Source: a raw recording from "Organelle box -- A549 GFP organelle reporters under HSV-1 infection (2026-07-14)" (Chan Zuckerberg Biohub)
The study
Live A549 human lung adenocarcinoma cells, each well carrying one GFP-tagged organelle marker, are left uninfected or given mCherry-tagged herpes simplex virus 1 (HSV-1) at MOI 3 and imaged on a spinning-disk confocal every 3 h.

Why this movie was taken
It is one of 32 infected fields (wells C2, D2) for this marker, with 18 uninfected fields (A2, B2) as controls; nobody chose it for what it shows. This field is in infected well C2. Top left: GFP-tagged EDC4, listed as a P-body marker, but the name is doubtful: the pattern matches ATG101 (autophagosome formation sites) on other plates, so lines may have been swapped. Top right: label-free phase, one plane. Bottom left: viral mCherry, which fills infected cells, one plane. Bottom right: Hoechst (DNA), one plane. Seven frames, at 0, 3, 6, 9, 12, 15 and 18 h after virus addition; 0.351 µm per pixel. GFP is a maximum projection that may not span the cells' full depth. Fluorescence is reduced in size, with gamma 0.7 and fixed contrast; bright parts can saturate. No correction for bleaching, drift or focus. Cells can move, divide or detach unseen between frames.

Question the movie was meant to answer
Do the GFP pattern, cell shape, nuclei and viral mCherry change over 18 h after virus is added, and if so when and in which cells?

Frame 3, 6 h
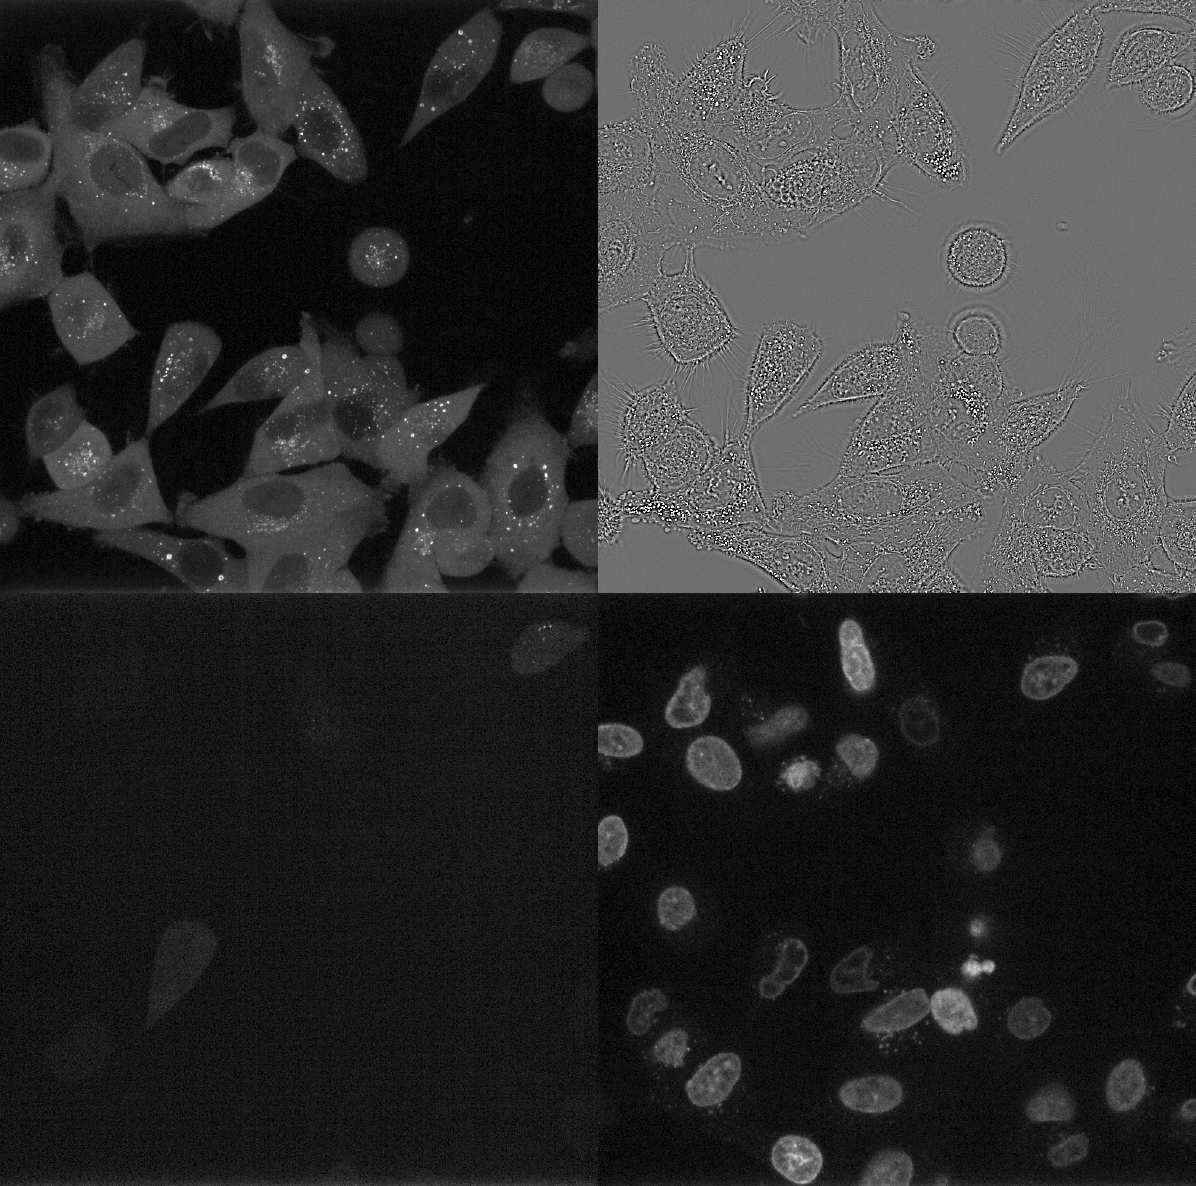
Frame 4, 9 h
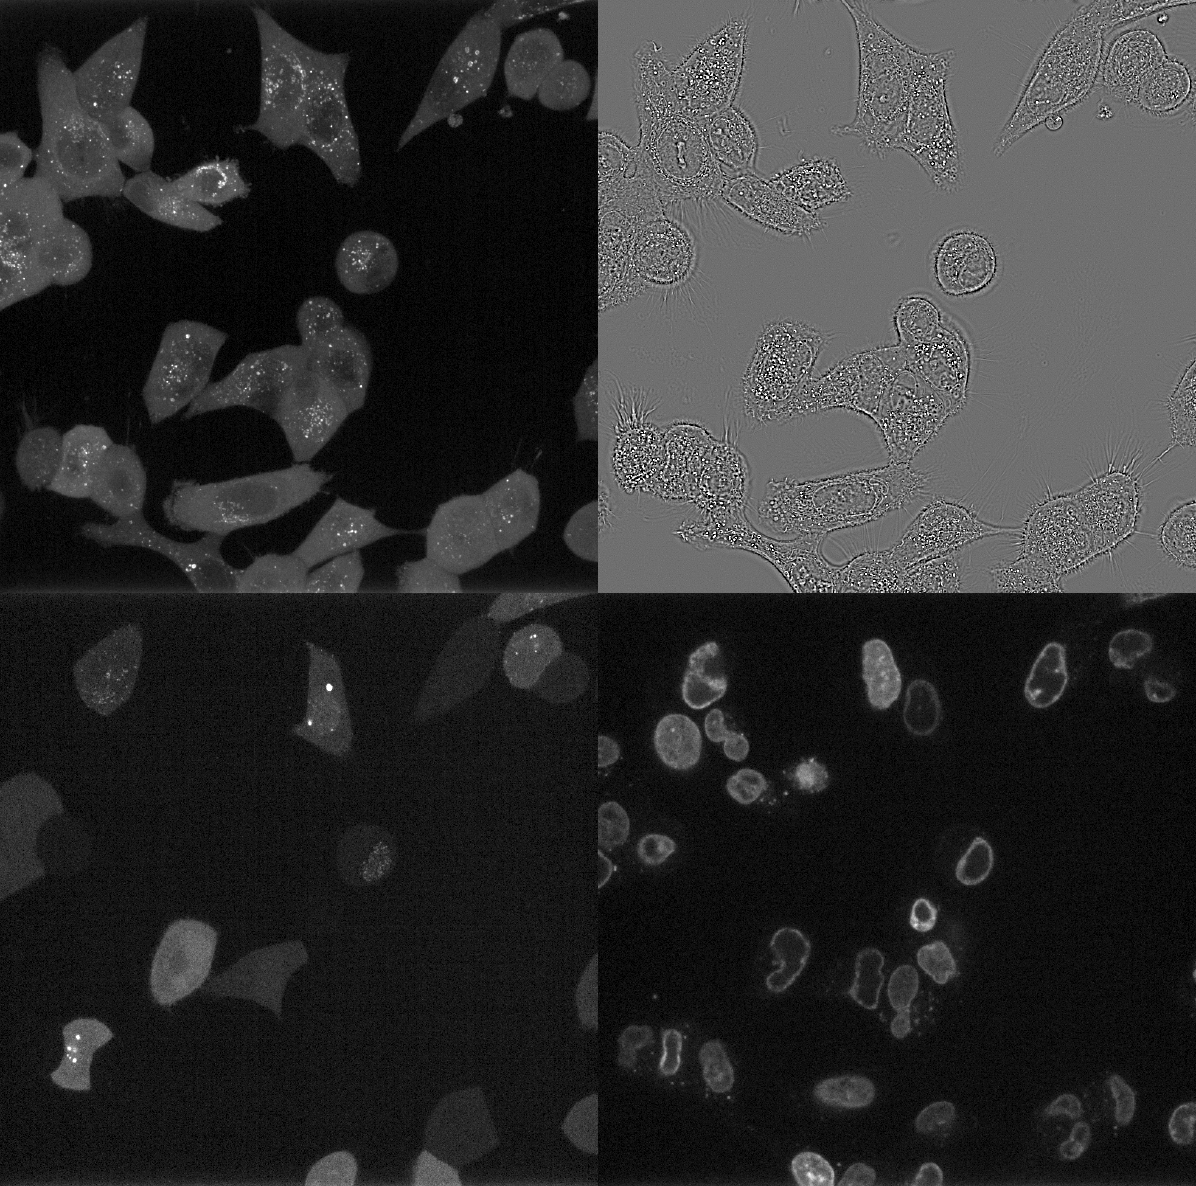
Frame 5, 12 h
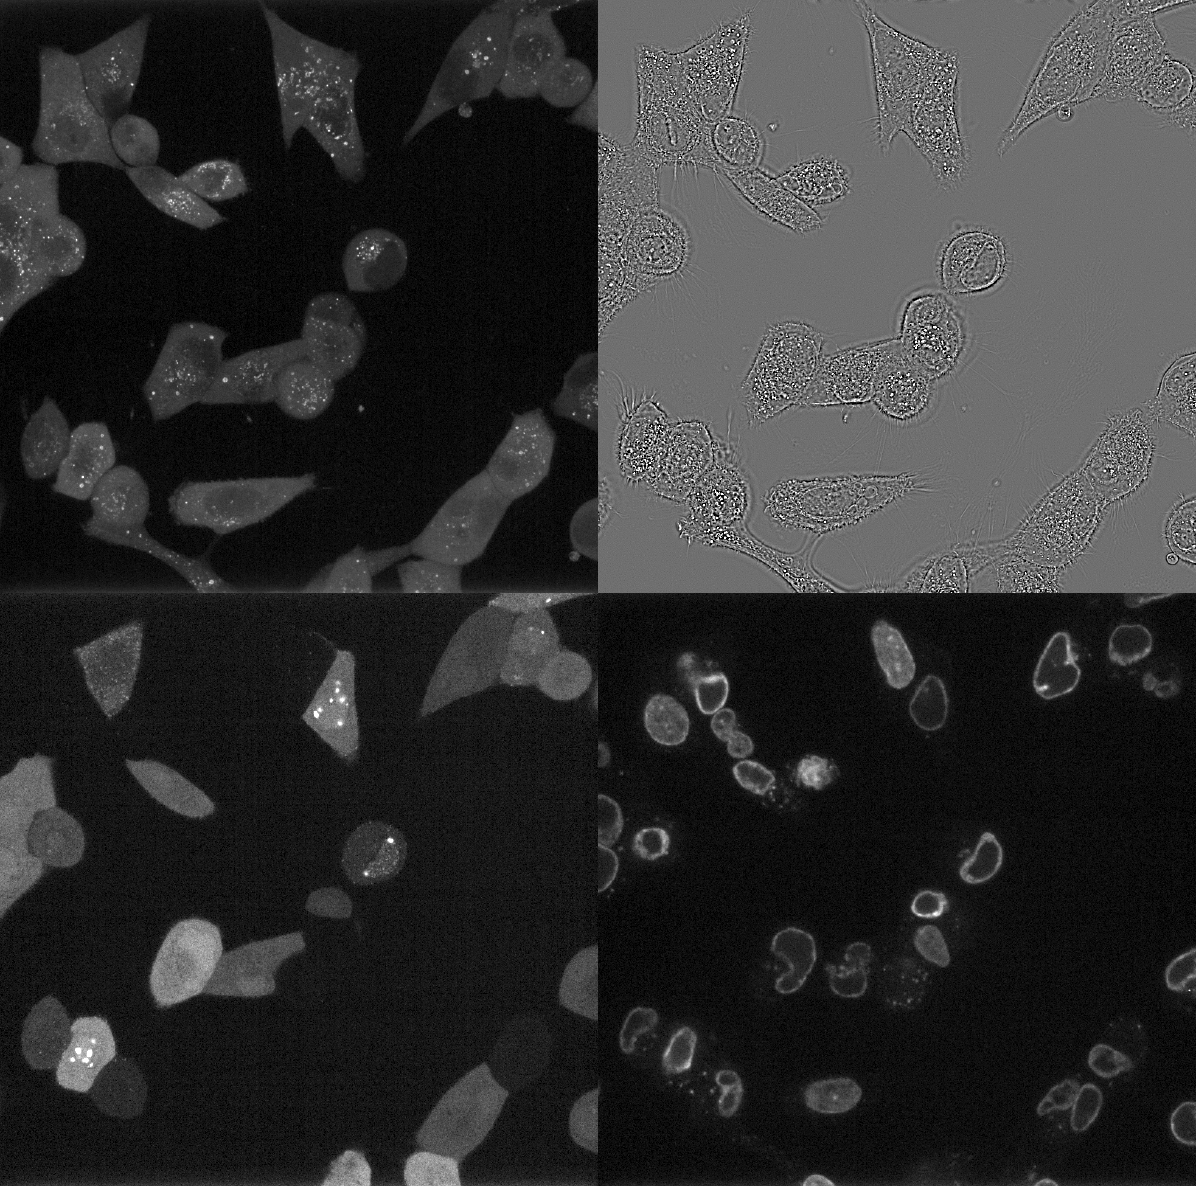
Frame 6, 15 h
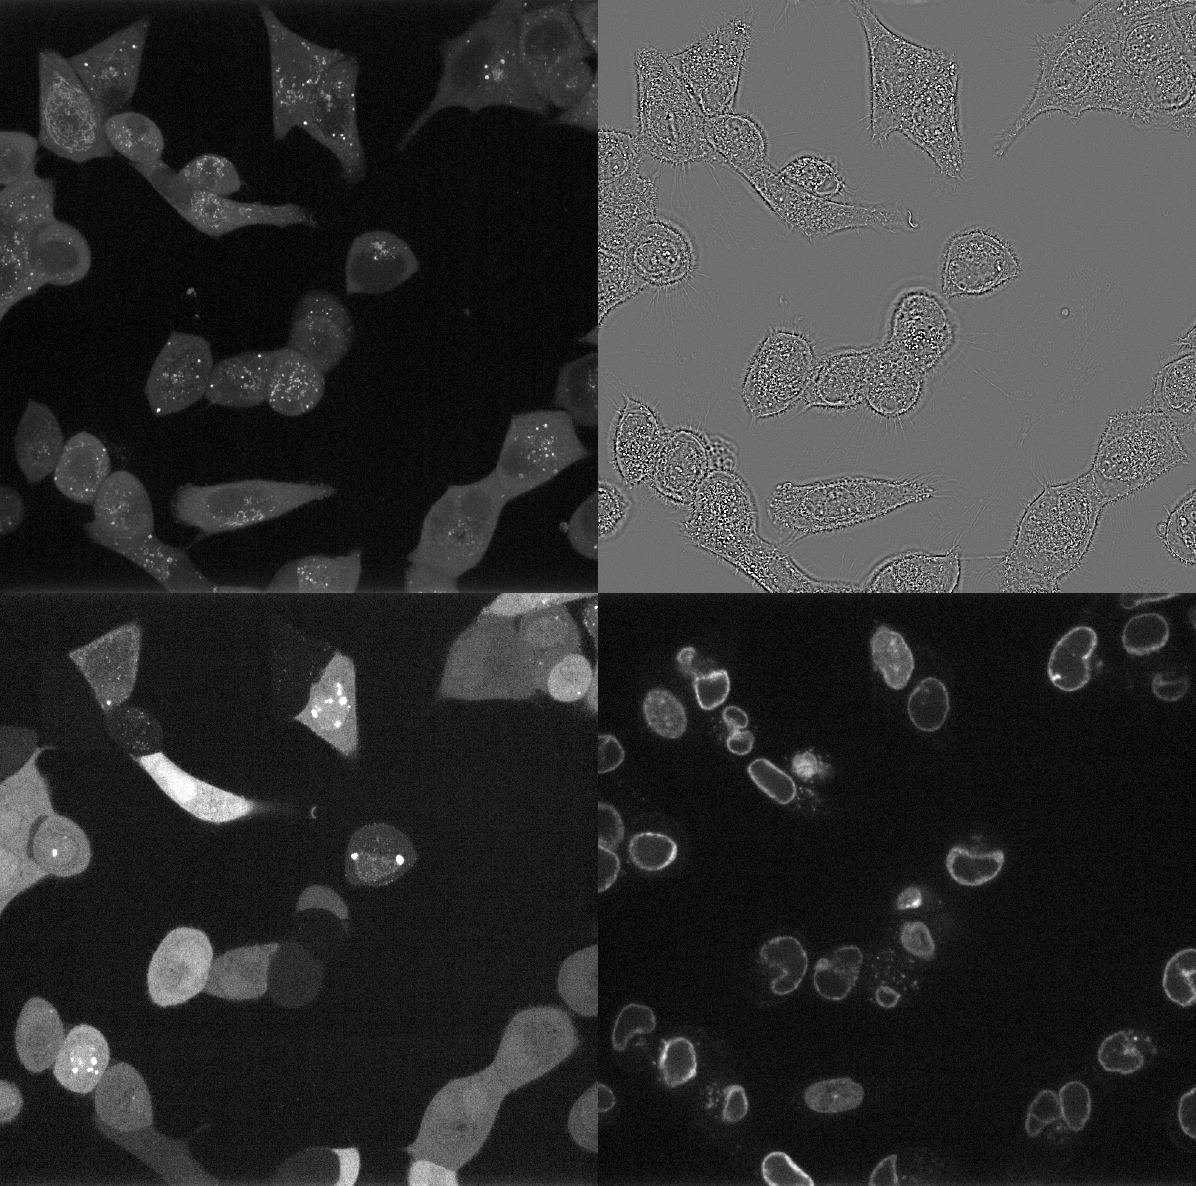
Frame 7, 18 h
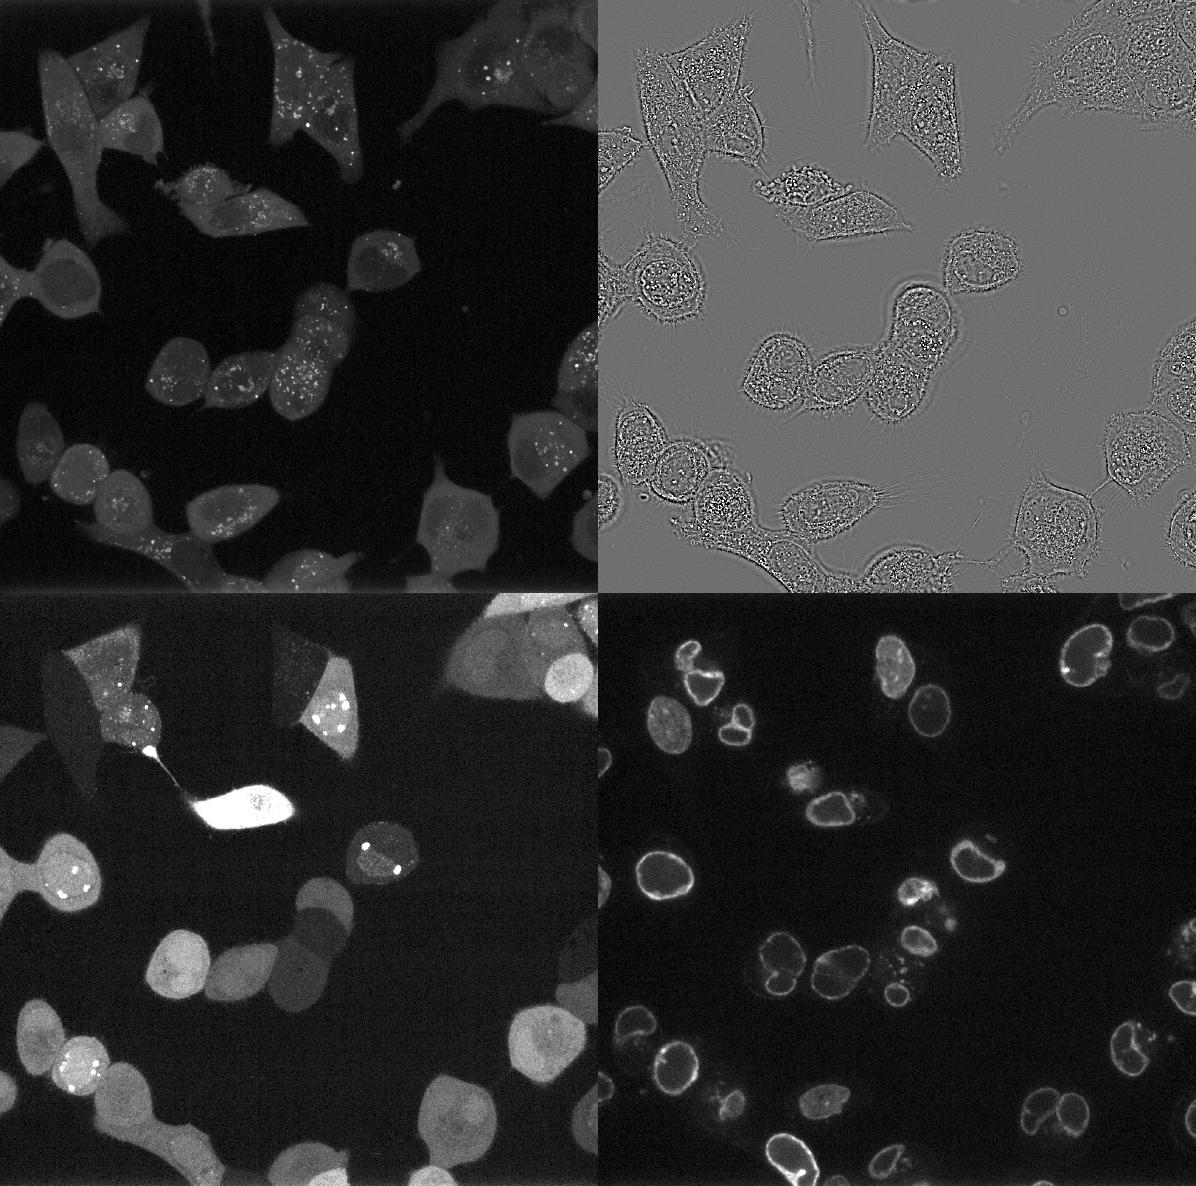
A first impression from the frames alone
Viral mCherry takes distinct forms in different cells (few large foci, many fine puncta, or smooth), not ordered by brightness. Seen: the dim sphere has nuclear puncta at 9 h, while the brighter two-lobed-nucleus cell is smooth. The upper-pair cell has a few large foci, and the upper-left cell has fine puncta that shift from over the nucleus at 9 h to across the cytoplasm at 12 h. Each pattern largely persists in its cell for hours. Inference: the form may reflect viral assembly stage, co-infection by genome variants with differing tag expression, or clumping of a tagged capsid protein. Concentration alone is a poor explanation. Saturation in the brightest cells can hide foci there.

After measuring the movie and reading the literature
Same virus, grainy or smooth glow by cell
In cells given one red-tagged herpes simplex virus stock, 25 of 66 measured nuclei held red grains or clumps while 41 glowed evenly at the same brightness and with equally altered DNA; why cells differ was not tested.

The cause cannot be tested in these data: the tag is unnamed, and there is no genotype, capsid stain or mCherry z-stack. What can be settled is the pattern.

Herpes simplex virus builds capsids in the nucleus and then exports them. A capsid tag should grain the nucleus and later speckle the cytoplasm; an unfused red protein should fill the cell evenly. Both appear here side by side. In four infected fields from two wells, 41 of 66 measurable nuclei are smooth and 25 granular, with only five near the boundary. A focus detector finds foci in 27 of 86 cells, in every field, and none in two uninfected fields. The two classes do not differ in brightness (p=0.96) or in how often chromatin is pushed to the nuclear rim (32/41 and 19/25).

Several measurements cut the other way. An unnormalised granularity index rose with brightness and showed no gap; shot noise would do this, but the correction was chosen afterwards. Among focal cells, brighter ones have more foci (rho 0.49). Six of 27 focal cells have foci that are not almost wholly nuclear.

The first reader was right that brightness does not order the forms, but the forms are less fixed than stated. In main, the sphere's nuclear grains at 9 h become two large foci by 12 h; the upper-pair cell does likewise; the left-edge round cell turns from smooth to focal at 15-18 h. Of 13 tracked cells, six were ever focal, six never, and one was too saturated. Persistence was not followed in other fields.

The grain-to-aggregate sequence matches published VP26 fusions, where aggregates are mostly capsid protein rather than capsids (PMC3432071). That paper found capsids in almost 90% of nuclei by 8 h (untagged virus, Vero), so a smooth majority is unexpected. A stock giving both capsid-bound and free mCherry fits best (about 45%), but reported reversion of tagged VP26 is to dark virus, not to free mCherry. A uniform virus whose tagged protein assembles in some cells and not in others is close behind (about 35%), and the smooth-to-focal cell favours it.

Could processing have made this? mCherry is one plane, not a projection; image reduction blurs single capsids, a missed plane can hide foci, and clipping hides them in the brightest cells. These can misclassify some cells but apply to both classes, and cannot create nuclear clumps absent from controls.

Foci are ordinary for a capsid tag. What is left as new is the split itself, and a caution: mCherry here may not be one uniform infection reporter. The construct's identity or a plaque-purified stock would settle it.

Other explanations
1. Genetically uniform capsid-tagged virus; cells differ in whether the tagged protein is taken into capsids or aggregates (about 35%). For: smooth-to-focal switch, diffuse fill in focal cells, more foci with more diffuse signal; aggregation depends on cell type and time (PMC3432071). Against: there almost 90% of nuclei held many capsids by 8 h (untagged virus, Vero, antibody), but 41/66 nuclei here are smooth at the last frame with the same chromatin rim. Not excluded: different cell and virus, and poorer resolution here.
2. One soluble mCherry that aggregates or enters lysosomes in some cells (about 10%). For: the record says mCherry 'fills infected cells'; six of 27 focal cells have foci that are not mainly nuclear. Against: nuclear grains in dim cells; 21/27 have at least 90% nuclear foci.
3. Sampling: single mCherry plane and reduced image size blur single capsids or miss foci (about 7% as sole cause). For: some foci vanish and return (top-right, upper-left). Against: same sampling for all cells; nuclei of smooth cells are in focus in Hoechst; six tracked cells stay negative in every frame. It certainly misclassifies some cells.
4. Brightness or saturation alone (under 3%): against; the unnormalised index in a check disagreed, as shot noise would make it.
5. Time since onset alone (under 5%): same-onset cells differ, but 3 h steps and 13 tracked cells limit this, and stage does shape the form.
6. Bleed-through (under 2%): GFP focus/ring 1.03.

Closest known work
Nearest: PMC3432071 (passages opened), tagged VP26 in HSV-1. Same: nuclei classed none/single/grainy/aggregate, aggregates increasing with time, cytoplasmic capsids, dependence on cell type. Differs: fixed Vero/RPE cells, GFP/CFP/mRFP tags; in the passages read, no large smooth-fill class and no cell followed live. Left as new: live grain-to-aggregate change in a few single A549 cells, and the 41 smooth : 25 granular split at equal brightness and chromatin rim.
PMC4664988 (passages opened): review; FP-VP26 including mCherry in PRV makes puncta and aggregates; mixed plaque types and putative compensating mutations. Differs: no smooth and focal cells from one stock followed live in the passages read.
PMC5977239 (passages opened): says some earlier VP26 fusions reverted to non-fluorescence; occasionally saw whole rounded cells filled without distinct pattern. Differs: stable HSV-2, no aggregates.
PMC10901367 (passages opened): dual HSV-1 reporter with eYFP and late mCherry-VP26; a candidate tag, single cells tracked; the passages read report onset and intensity, not form.
PMC5138200 (passages opened): three-colour HSV-1 mixtures, few genomes expressed per cell; no foci.

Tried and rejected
First spot detector missed obvious focal cells because foci inflated its own noise estimate; replaced. Automatic cell segmentation merged neighbours, so discs were hand placed. Raw granularity index appeared continuous and rose with brightness; normalising by level and subtracting noise removed the trend and exposed the two groups. This normalisation was chosen after seeing a check, so it is exploratory. Smooth cells as an earlier chromatin stage: not supported. Nuclear:cytoplasmic diffuse ratio, 1.27 focal vs 1.15 smooth, overlaps and is not diagnostic. An earlier wording, 'persistently smooth in about 70%', was withdrawn: only 13 cells were tracked, and the threshold-free count is 41/66. No formal bimodality test and no well-level statistics (two wells; cells within a well are not independent). The preprint on the dual mCherry-VP26 virus could not be searched.

